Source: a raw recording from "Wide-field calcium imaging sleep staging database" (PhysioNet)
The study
A collection of widefield GCaMP recordings from 12 mice at 16.81 Hz, which the authors scored in 10 s epochs as wake, NREM, REM or artefact. It was made as a database for sleep staging.

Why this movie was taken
It is one recording of many, not chosen for what it shows; the minute was picked to hold a change of scored state if there was one. The authors' scores are awake 0-30 s, NREM sleep 30-40 s, awake 40-60 s. No stimulus or treatment is mentioned. The view is the whole dorsal cortex, front apparently up; single cells are not resolved. GCaMP reports calcium: mid-grey is baseline, white +1.4%, black -1.4%, with one contrast for the whole movie; outside the brain is also black. The data are as the authors processed them, and the whole-brain mean appears to have been removed, so shared slow waves are hidden and regions can look opposed. There are 504 frames over 60 s (about 0.12 s apart), each the mean of 2, enlarged 4-fold; the file check counts only about 252 as distinct. Scale and exact GCaMP line are not given.

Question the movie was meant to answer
How is calcium activity distributed over the dorsal cortex from moment to moment, and does its pattern differ, if at all, between epochs scored awake and NREM sleep?

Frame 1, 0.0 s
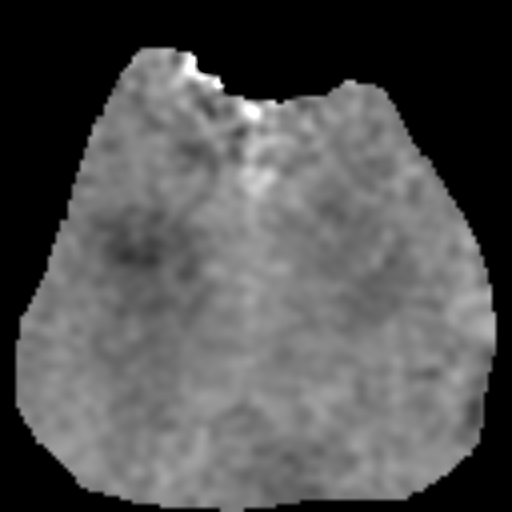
The whole dorsal cortex of both hemispheres is in view: frontal and motor areas toward the front, somatosensory cortex to the side, retrosplenial cortex along the posterior midline, and visual cortex behind. Each point pools GCaMP from many cells and their processes, and calcium enters those neurons when they depolarise and fire, so the signal follows local population activity smoothed by the indicator's slow kinetics. Callosal fibres and shared thalamic input normally couple matching areas across the midline. In waking, acetylcholine and noradrenaline keep the cortex depolarised and activity regionally varied; in NREM, neurons alternate between up and down states, sending slow waves across the cortex. The recording asks whether that shift shows in the regional pattern, although removing the whole-brain mean would hide its most synchronous part.

The mouse is scored awake, and most of its cortex sits close to baseline. Probable sensorimotor cortex of one hemisphere is less active than the brain average, with a fainter, broader dip in the other; a single moment cannot show how strongly the two sides are coupled. Medial frontal cortex is modestly above average. The intense spots at the anterior margin are too small and sharp to be read safely as neuronal; vessels or edge movement could produce them.

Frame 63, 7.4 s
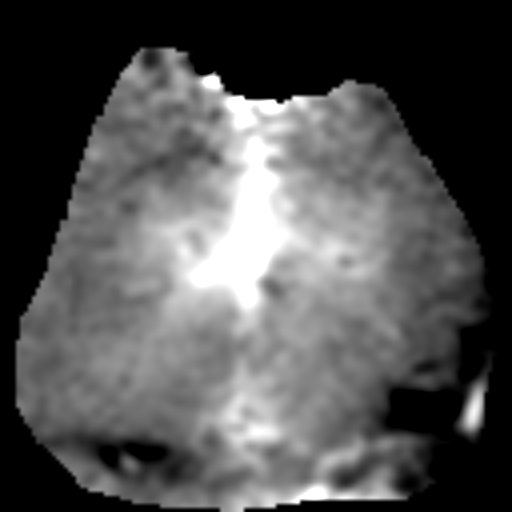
The cortex stays near baseline for about seven seconds, with small, regionally varied fluctuations typical of quiet waking. Lateral somatosensory cortex of one hemisphere is about 0.3-0.5% below average for the first 3.5 s, with a weaker dip in the other; between about 3.5 and 5.5 s a shallower, paired dip lies farther back in posterolateral somatosensory cortex and has gone by 6.2 s. Frontal motor cortex of both hemispheres rises by about 0.2% at the same time, from 3.5 to 5.5 s. Callosal and shared thalamic input could pair these changes, while mean removal exaggerates the opposition between front and side. The first medial frontal rise reversed within about a second alongside the unstable anterior margin, so it may not have been neuronal.

The mouse then probably moves. Medial sensorimotor cortex of both hemispheres starts rising at 7.2 s, stronger on one side, and by 7.4 s a signal beyond +1.4% fills the midline from frontal cortex to about the front of retrosplenial cortex. In other awake mice, movement recruits motor and limb areas, so the paired rise may be firing, and it leads the midline strip by about 0.2 s. However, sharply bounded extremes at the posterior and lateral margins point to brain displacement, and the brightest strip follows the sagittal sinus, so motion or blood-volume change may supply much of it.

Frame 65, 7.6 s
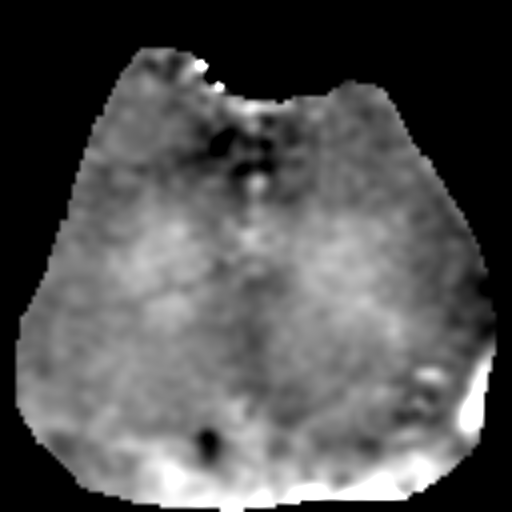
The mouse is probably still moving, and venous blood and brain displacement now explain the midline signal better than neurons do. The strip beyond +1.4% over frontal and medial cortex is gone within about 0.12 s, faster than a large GCaMP population signal would normally decay. In its place, a deep dip briefly follows the course expected of the posterior sagittal sinus and its junction with the transverse sinuses, then largely clears by 7.6 s as the posterior margin turns strongly positive. Such a swing suggests shifting tissue or venous volume, so the midline rise at 7.4 s was probably mostly not calcium.

Sensorimotor cortex behaves differently: one hemisphere is already near its peak at 7.4 s, the other peaks near +1% at 7.5 s, and both are still raised at 7.6 s. Removing the mean while the sinuses were so dark may have lifted the rest of cortex at 7.5 s, but the matching patches begin before that dip and outlast it, so limb and motor areas may be responding to movement. Residual motion could still contribute.

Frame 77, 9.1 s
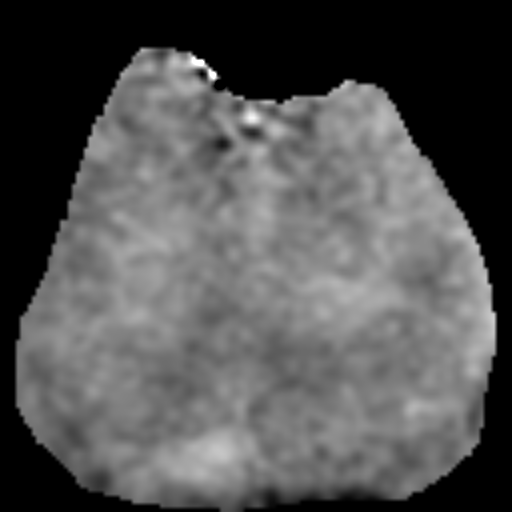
The sensorimotor cortex of both hemispheres seems to be relaxing after a brief shared response, as the probable movement ends. Its two broad patches stay modestly above average from 7.6 to about 8.5 s, while signals along the posterior and lateral margins change from one moment to the next. Because the patches do not follow each swing of the margins, calcium in limb and motor areas is the better explanation; falling firing and the indicator's decay would both spread the decline over time. Slow changes in blood volume could still contribute.

The hemispheres do not recover identically. One returns to baseline by about 8.7 s, while the other keeps a narrower focus in posterior somatosensory or parietal cortex, still about 0.35% above average at 9.1 s, perhaps from uneven sensory feedback.

The posterior edge largely settles by 8.8 s, as expected if brain and vessels return to position. A faint rise then remains in posteromedial, probably visual, cortex of one hemisphere, but it lies where the signal was strongly negative at 8.3 s, so vascular rebound is as plausible as firing.

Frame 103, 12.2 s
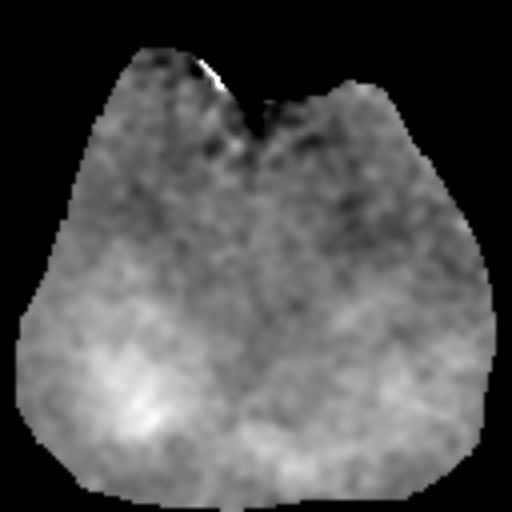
Probable visual and posterior parietal cortex fires two brief bursts during quiet waking, while most other regions stay close to baseline. The first, at 10.7-10.9 s, reaches about +0.8% in one hemisphere and under half that at the matching place in the other, then is gone by 11.1 s. The second climbs from near baseline to +0.9% within about 0.12 s and peaks near +1.1% at 12.2 s, again with a weaker partner, and reaches forward into somatosensory cortex. Both patches are soft-edged and share the same centre while the posterior and lateral margins stay still, and each rises too fast for blood volume, so brief volleys of firing fit best. Spontaneous events, visual input or small movements could each drive them; a drowsy mouse may produce local slow waves before sleep is scored.

Anterior sensorimotor cortex dips in both hemispheres with the second burst but hardly with the first. Mean removal pushes down regions that do not join in, yet should have done so both times, so its neurons may really be quieter at 12.2 s. The sharp loss at the front midline is probably vascular.

The residual parietal focus left after the movement fades by about 10 s, and the posteromedial rise in that margin by 10.6 s. A separate faint rise near the posterior midline, present from 11.1 s, precedes the second burst.

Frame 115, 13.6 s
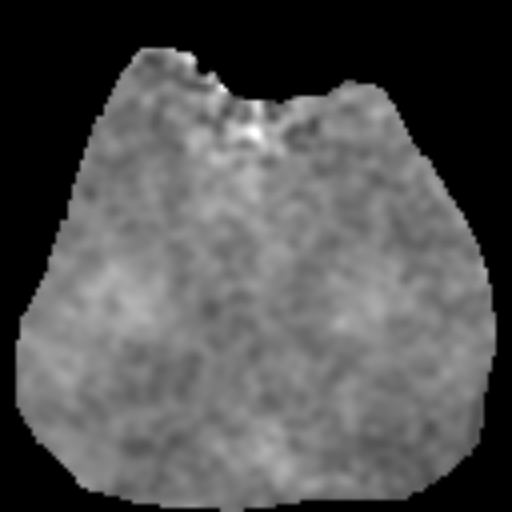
The second posterior burst ends abruptly, leaving a weaker, longer-lasting pattern shared by both hemispheres. The strong visual-parietal focus is nearly gone by 12.4 s, about 0.25 s later. So quick a loss requires a brief volley and a fast GCaMP; if the indicator is the GCaMP6f line used in this laboratory's earlier work, it can follow signals up to about 2-4 Hz [PMC5648115]. A weaker burst, about +0.4%, returns to the same visual-parietal patch at 13.2 s.

Somatosensory cortex farther forward stays active in one hemisphere, fluctuating between about +0.3 and +0.6% and strongest from 12.8 to 13.2 s, with a fainter match across the midline. That persistence suits continuing activity in coupled areas better than a single jolt. Anterior sensorimotor cortex remains below average on both sides until 13.4 s, unevenly, and recovers by 13.6 s. Because this dip outlasts the burst, subtracting the burst from the mean cannot explain all of it; locally reduced firing or slower blood-volume change probably contributes.

The posterior midline rise also weakens by 13.6 s. Medial frontal cortex is intermittently raised, but sharp, shifting signals at its margin make a vascular or motion source likely.

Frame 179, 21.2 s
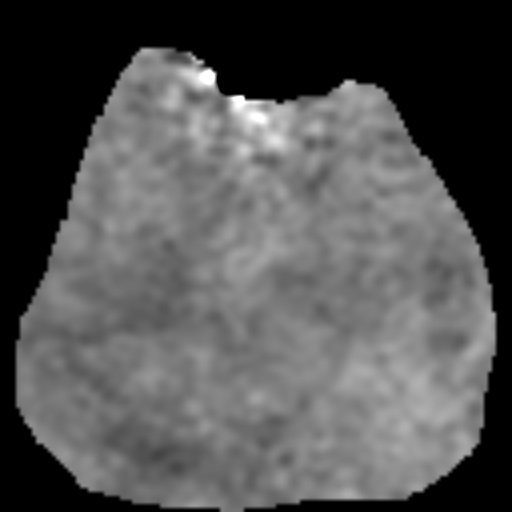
The mouse probably moves briefly at 13.7-14.1 s and again at 17.1-17.2 s: each time the posterior edge and one lateral margin brighten abruptly and then clear, as expected of brain displacement or shifting venous blood. Around these movements the cortex takes on a front-to-back contrast. Frontal motor cortex of both hemispheres is about 0.2-0.4% above average from 15.4 to 20 s, except for a loss lasting up to a second that begins with the second movement. The two frontal rises are therefore better read as one episode interrupted by movement than as separate spontaneous fluctuations. Matching motor patches fit callosal and shared thalamic drive; mean removal probably exaggerates the opposite sign behind them.

Visual-parietal cortex of the hemisphere that gave the stronger bursts falls below average by 15 s and stays at about -0.3 to -0.5% until 20.5 s, through both frontal rises and the gap between them, weakening by 21.2 s. Hindlimb-parietal cortex dips on both sides, less in the other hemisphere. Its neurons may be quieter, but a dip lasting over five seconds also suits changing blood volume absorbing fluorescence.

At 18.7 s, paired bright and dark branching lines trace probable vessels near the frontal midline, strengthening the displacement explanation there. The posterior midline rise is still clear at 14.9 and 16.1 s.

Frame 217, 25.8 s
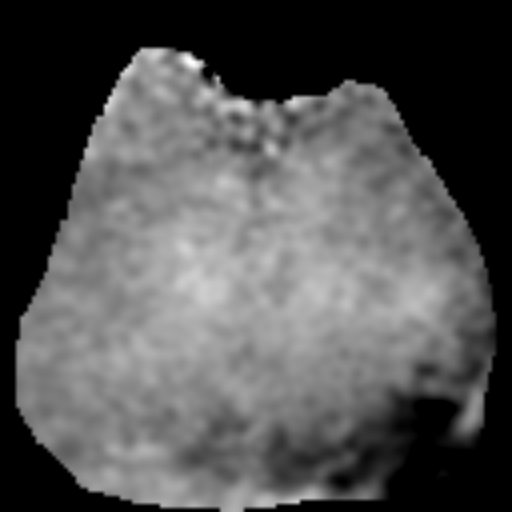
The mouse probably moves again just before 25.8 s, ending about four seconds of quiet waking. Within about 0.12 s, the posterolateral cortex of the hemisphere opposite the long posterior dip falls below -1.4%, with a bright rim beside it. Cortical neurons are unlikely to produce so deep and sharp-edged a loss from near baseline. Brain displacement, probably with a shift of blood in the transverse sinus, fits better.

Medial sensorimotor cortex rises in both hemispheres by about 0.4-0.5%, much as at 7.5 s, so movement may again be recruiting limb and motor areas. Subtracting a mean lowered by the dark corner would also lift everything else, though it would not by itself create the local peaks.

The broad visual-parietal dip ends by 21.7 s, when that cortex briefly rises in both hemispheres. A narrower dip nearer the posterior midline instead deepens to about -0.6% from 22.5 s and lasts until 25.6 s. Its slow course and band along the posterior edge favour venous blood volume over reduced firing. Lateral somatosensory cortex on that side is low twice, by about 0.3% near 22 s and again from 23.5 to 25.2 s, reaching baseline between; fluctuating local firing could do this, though blood volume is not excluded.

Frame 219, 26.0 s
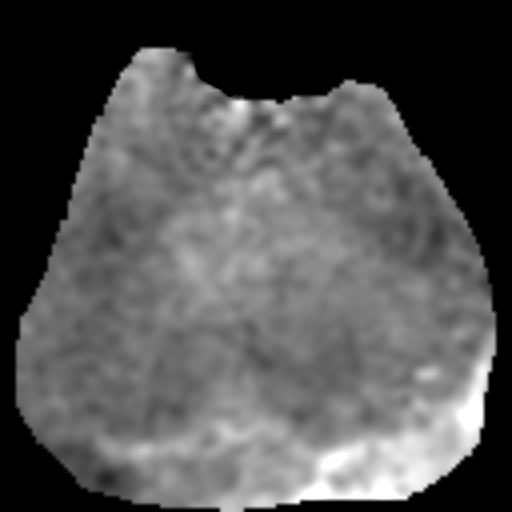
The mouse is probably still moving, with brain and vessels shifting back or overshooting. The posterolateral cortex that lay below -1.4% recovers mostly by 25.9 s, then its outer margin exceeds +1.4% by 26.0 s. GCaMP cannot swing that far in about 0.25 s, and a small spot just inside the margin also turns from dark to bright. The opposite posterior corner meanwhile darkens, which fits the brain tilting or sliding, perhaps with venous blood moving through the transverse sinuses.

Most other cortex dims as that corner brightens, so mean removal probably supplied much of the broad rise at 25.8 s. Medial sensorimotor cortex nevertheless stays modestly above average, more clearly in one hemisphere, even though the subtraction should now push it down. That supports some movement-related firing in limb and motor areas, though displacement could still contribute. Anterolateral, probably somatosensory, cortex dips on both sides; the subtraction alone would not create these local troughs, but quieter firing is not established.

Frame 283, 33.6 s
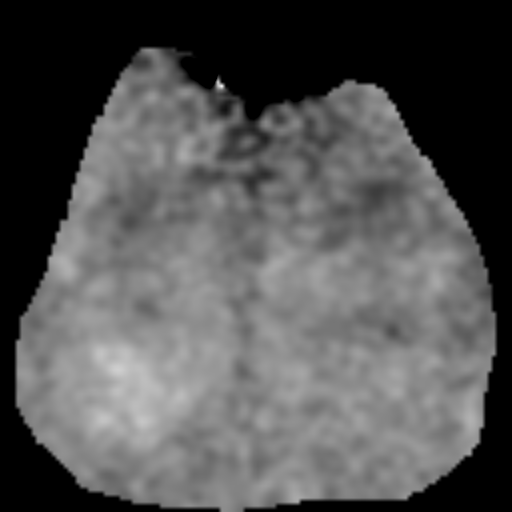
The cortex enters the epoch scored NREM through gradual regional changes, not a switch at the boundary, and probable visual-parietal cortex then starts to burst. Brain and vessels settle within about half a second of the 26.0 s movement. Anterior sensorimotor cortex of both hemispheres falls at about 29.6 s, just before the scored boundary, by 0.3% on one side and less on the other, and stays low until about 31.9 s before nearing baseline. Lateral somatosensory cortex rises on both sides from 30.2 to 30.7 s, and a brief bright posterior and lateral margin at 30.8-30.9 s suggests a small twitch or venous shift.

From 32.8 s, soft-edged bursts appear at matching visual-parietal places in both hemispheres, at 32.8-32.9 and 33.2-33.4 s, with the next starting at 33.6 s. Each lasts about 0.2-0.4 s and reaches +0.7 to +0.8% in the hemisphere opposite the bright corner at 26.0 s, roughly half that in the other. Local NREM up states could do this: slow waves alternate depolarised and silent states at 0.5-4 Hz [PMC5648115], and many sleep waves are confined to part of the cortex [PMC6342525]. Each burst resembles those at 10.9 and 12.2 s in wake, so one alone does not mark sleep; mean removal may hide more widely shared waves and deepen the anterior dips.

The narrow dark midline and sharp frontal loss at 33.6 s fit sagittal sinus blood volume or slight displacement better than reduced firing.

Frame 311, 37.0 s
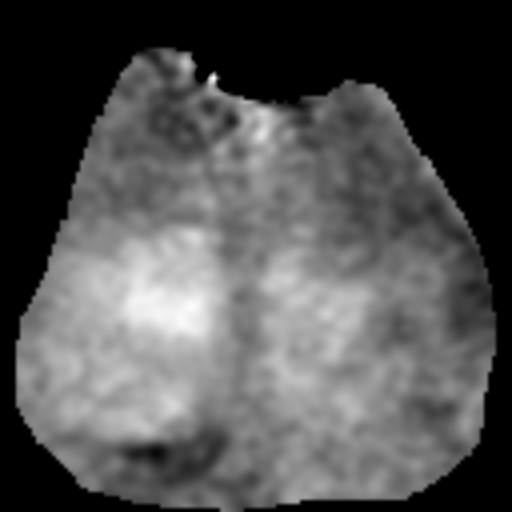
Visual-parietal cortex now fires in a train of bursts within scored NREM, strongest at 33.8, 34.6, 35.1, 35.4, 35.9 and 36.4 s. In the stronger hemisphere each reaches about +0.9 to +1.1% and falls part-way back, to about +0.2 to +0.6%, before the next; the matching area across the midline bursts at the same moments at about half the size. Intervals of 0.4-0.8 s put the train at about 1-2 Hz, within the slow-wave range of NREM, so repeated local up states, shared through callosal or thalamic drive, are the likeliest cause. GCaMP's decay could bridge successive bursts and hold the average up between them. The swings are too fast for blood volume and much weaker at the posterior edge, though a slower vascular change could lie beneath them. Anterior sensorimotor cortex stays 0.3-0.9% below average on both sides, deeper opposite the stronger visual response, and mean removal probably exaggerates this. The repetition, unlike the few scattered bursts in wake, makes a sleep link plausible, but one episode cannot establish it.

From 36.5 s the activity passes forward within that hemisphere: visual cortex drops to about +0.2% by 36.9 s while medial parietal and hindlimb somatosensory cortex climbs to about +1.2% by 37.0 s. This may be spreading activity or a separate event. A sharp dark crescent behind visual cortex and a darker opposite lateral margin appear at 37.0 s, so a twitch or venous shift may contribute.

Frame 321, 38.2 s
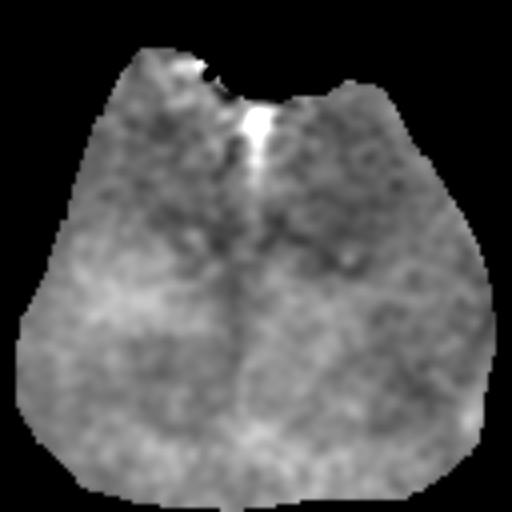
The posterior episode is subsiding, with visual cortex declining before parietal and somatosensory cortex. In the stronger hemisphere, visual cortex falls from about +0.5% at 37.2 s to +0.1% by 37.5 s, while a parietal-somatosensory band extends laterally, surges again to about +1% at 37.8-37.9 s and drops to +0.3 to +0.5% by 38.2 s. A weaker match declines across the midline. Areas falling silent at different times fit this phase better than a wave still travelling forward, because the band's front edge hardly advances. The dark crescent behind visual cortex clears within about 0.3 s, so that displacement does not explain the longer-lived band. Local NREM up states remain plausible, but blood volume is not excluded.

The frontal midline brightens over about a second to beyond +1.4%, as a narrow strip along the sagittal sinus. Less absorbing venous blood or displacement fits better than firing. The opposite posterolateral margin darkens at 37.8-37.9 s, together with the band's second surge, and largely recovers by 38.2 s. A twitch or early arousal may therefore be involved, and movement or mean removal may have added to that surge; the wake score starts only at 40 s.

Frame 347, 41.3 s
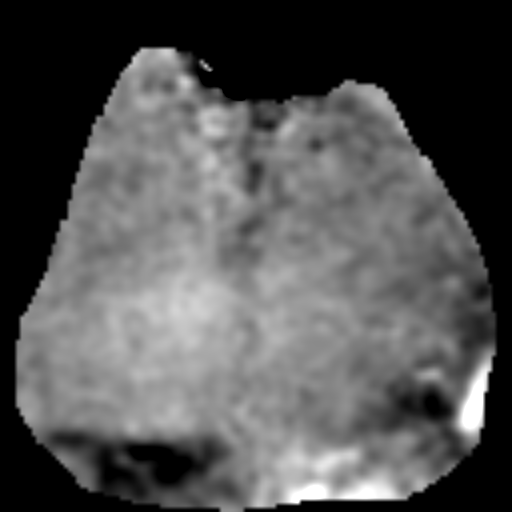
The cortex loses its front-to-back contrast before the scored return to wake, and the mouse then probably moves. The parietal-somatosensory band is gone by 39.2 s. By 39.7 s the pattern has weakly reversed, with frontal motor cortex slightly above average and somatosensory areas of both hemispheres slightly below. Falling local firing as sleep lightens could produce this, but mean removal exaggerates such opposition, and 10 s scoring cannot time an awakening.

The frontal sinus strip lasts beyond 39.2 s, shrinks to the margin by 39.7 s and turns dark in places by 41.3 s. Its roughly two-second course suits changing venous volume better than a single twitch.

Between 40.8 and 41.3 s the posterior margins swing in opposite directions, with a bright lateral rim beside a dark patch, as expected if the brain slides or tilts. Medial parietal and hindlimb cortex rises softly, mainly in the hemisphere with the dark margin; movement-related firing is plausible, but displacement could contribute.

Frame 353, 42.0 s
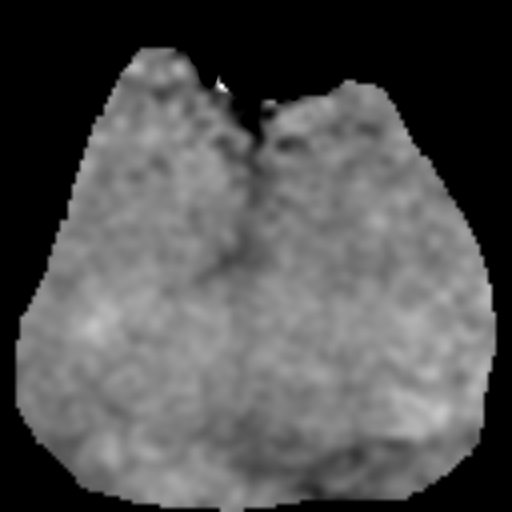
The mouse's brain and vessels are probably settling back after the movement. The paired margin signals hold until 41.6 s, then the lateral rim beyond +1.4% is gone within about 0.12 s and the opposite dark patch clears by 41.9 s. A held displacement that is then released explains this better than firing, because a large GCaMP signal would not normally vanish so fast. Small bright spots just inside the rim stay in place as they fade, like a vessel edge. The posterior margin of that hemisphere passes through baseline to slightly dark by 42.0 s, suggesting rebound or refilling veins.

Medial parietal and hindlimb cortex relaxes more gradually, becoming broader and weaker from 41.6 s. Falling firing could do this, but its decline largely parallels the margins, so mean removal or displacement may have supplied more of that rise than I suggested.

A faint lateral, probably somatosensory, focus is left in one hemisphere, too recent to interpret. The frontal midline flickers dark along the sagittal sinus and a probable tributary, so it looks vascular.

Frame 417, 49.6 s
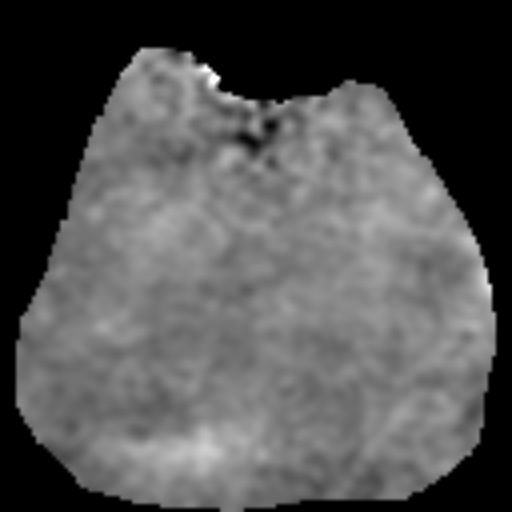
The waking cortex now favours the front: sensorimotor areas of both hemispheres rise together near 43 s, again at 46.4 s and most lastingly from 48.1 s, while posterior parietal and lateral visual cortex is about 0.1-0.4% below average. The mouse probably moves at 44.6-44.7 and 46.5 s, when the posterior and lateral margins swing abruptly, and branching vessels stand out near the frontal midline at 48.3 s. Movement could therefore recruit limb and motor areas for the later rises, with displacement adding to the signal; the rise near 43 s comes without such a swing. Callosal and shared thalamic drive could pair the hemispheres, although only one shows a clear somatosensory band at 47.1 s. The arrangement is roughly the reverse of the scored-NREM contrast and resembles 16.1 and 18.7 s, so it suits waking without marking it uniquely. Mean removal probably deepens the posterior dips. About half of the 48 s rise remains at 49.6 s.

A posteromedial band along the posterior edge of one hemisphere brightens just after each disturbance: to about +0.8% at 44.8 s, more weakly at 46.9 s, and to about +0.7% at 48.8 s, still present at 49.6 s. Local firing is possible, but these steps favour displacement or a venous shift. The faint lateral focus at 42.0 s did not last.

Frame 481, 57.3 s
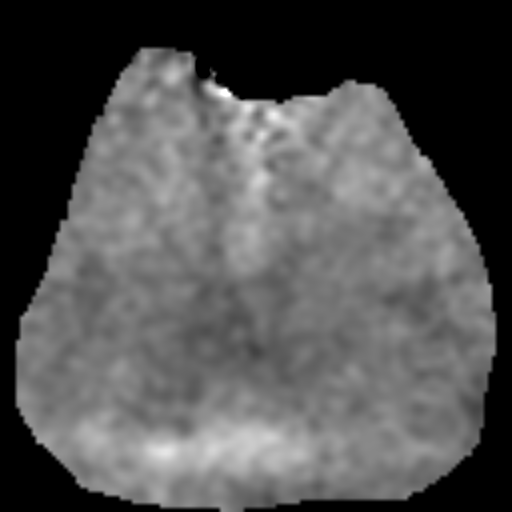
The waking cortex drops its frontal pattern and moves through several regional arrangements rather than settling into one. Anterior sensorimotor cortex stays about 0.2-0.4% above average in both hemispheres until 52 s, then falls below it by 52.5 s. Medial parietal and hindlimb cortex sinks as it falls, together on the two sides, to about -0.6 and -0.45% near 53.7 s, and recovers by 55 s. Lateral somatosensory cortex is raised on both sides at 53.0-53.5 s, but one side falls below average near 54 s while the other stays up, and both are raised again at 55.5-55.9 s, when the dip lies farther forward in sensorimotor cortex. Visual-parietal cortex is slightly raised on both sides from 54 to 55.5 s. The closely matched medial dip fits coupled areas changing their firing, perhaps with small movements or arousal; lateral cortex is less tightly paired, and mean removal exaggerates the opposition.

The posteromedial band persists until 53.4 s, weakens and is nearly absent at 55.9 s, then flares across the midline at 57.3 s within about 0.12 s. So sudden an onset along the posterior edge suggests movement displacing the brain or its venous blood. The frontal sagittal sinus, dark until 52.5 s, turns positive near 53.5 s and again from 56 s, so venous change may contribute to both. The band hugs the posterior edge, unlike the broader visual-parietal bursts in scored NREM.

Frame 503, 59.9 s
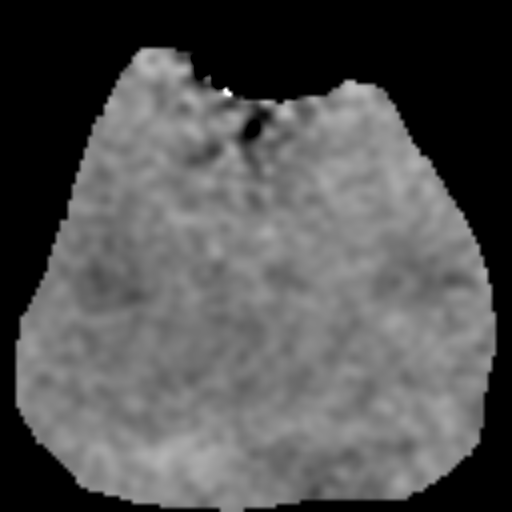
The waking cortex returns close to baseline, then lateral somatosensory cortex, probably including whisker cortex, becomes relatively quieter. One hemisphere leads: its dip is faint at 57.3 s and deepens to about -0.35% by 59.0 s, while the other joins only from about 59 s, reaching -0.2%. Both are still low at 59.9 s, reversing the lateral rise of 53.4-55.9 s. The soft edges suit falling firing, and the late match could reflect coupling across the midline, though the delay shows the pairing is loose and blood volume could contribute.

The posterior band swings from bright to nearly its opposite, below -1% in one hemisphere, between 57.3 and 57.4 s and returns toward baseline at the next moment, too fast for calcium. Displacement or a venous shift therefore explains much of that flare. A faint posteromedial patch remains in one hemisphere, while the opposite posterior edge darkens intermittently. The frontal midline then falls below -1.4% in a small, sharp spot among branching vessels, so it is probably vascular.

Neither a sustained posterior rise nor a train of visual-parietal bursts like the scored-NREM episode appears in this final wake period, but one brief NREM epoch cannot establish a state-specific pattern.

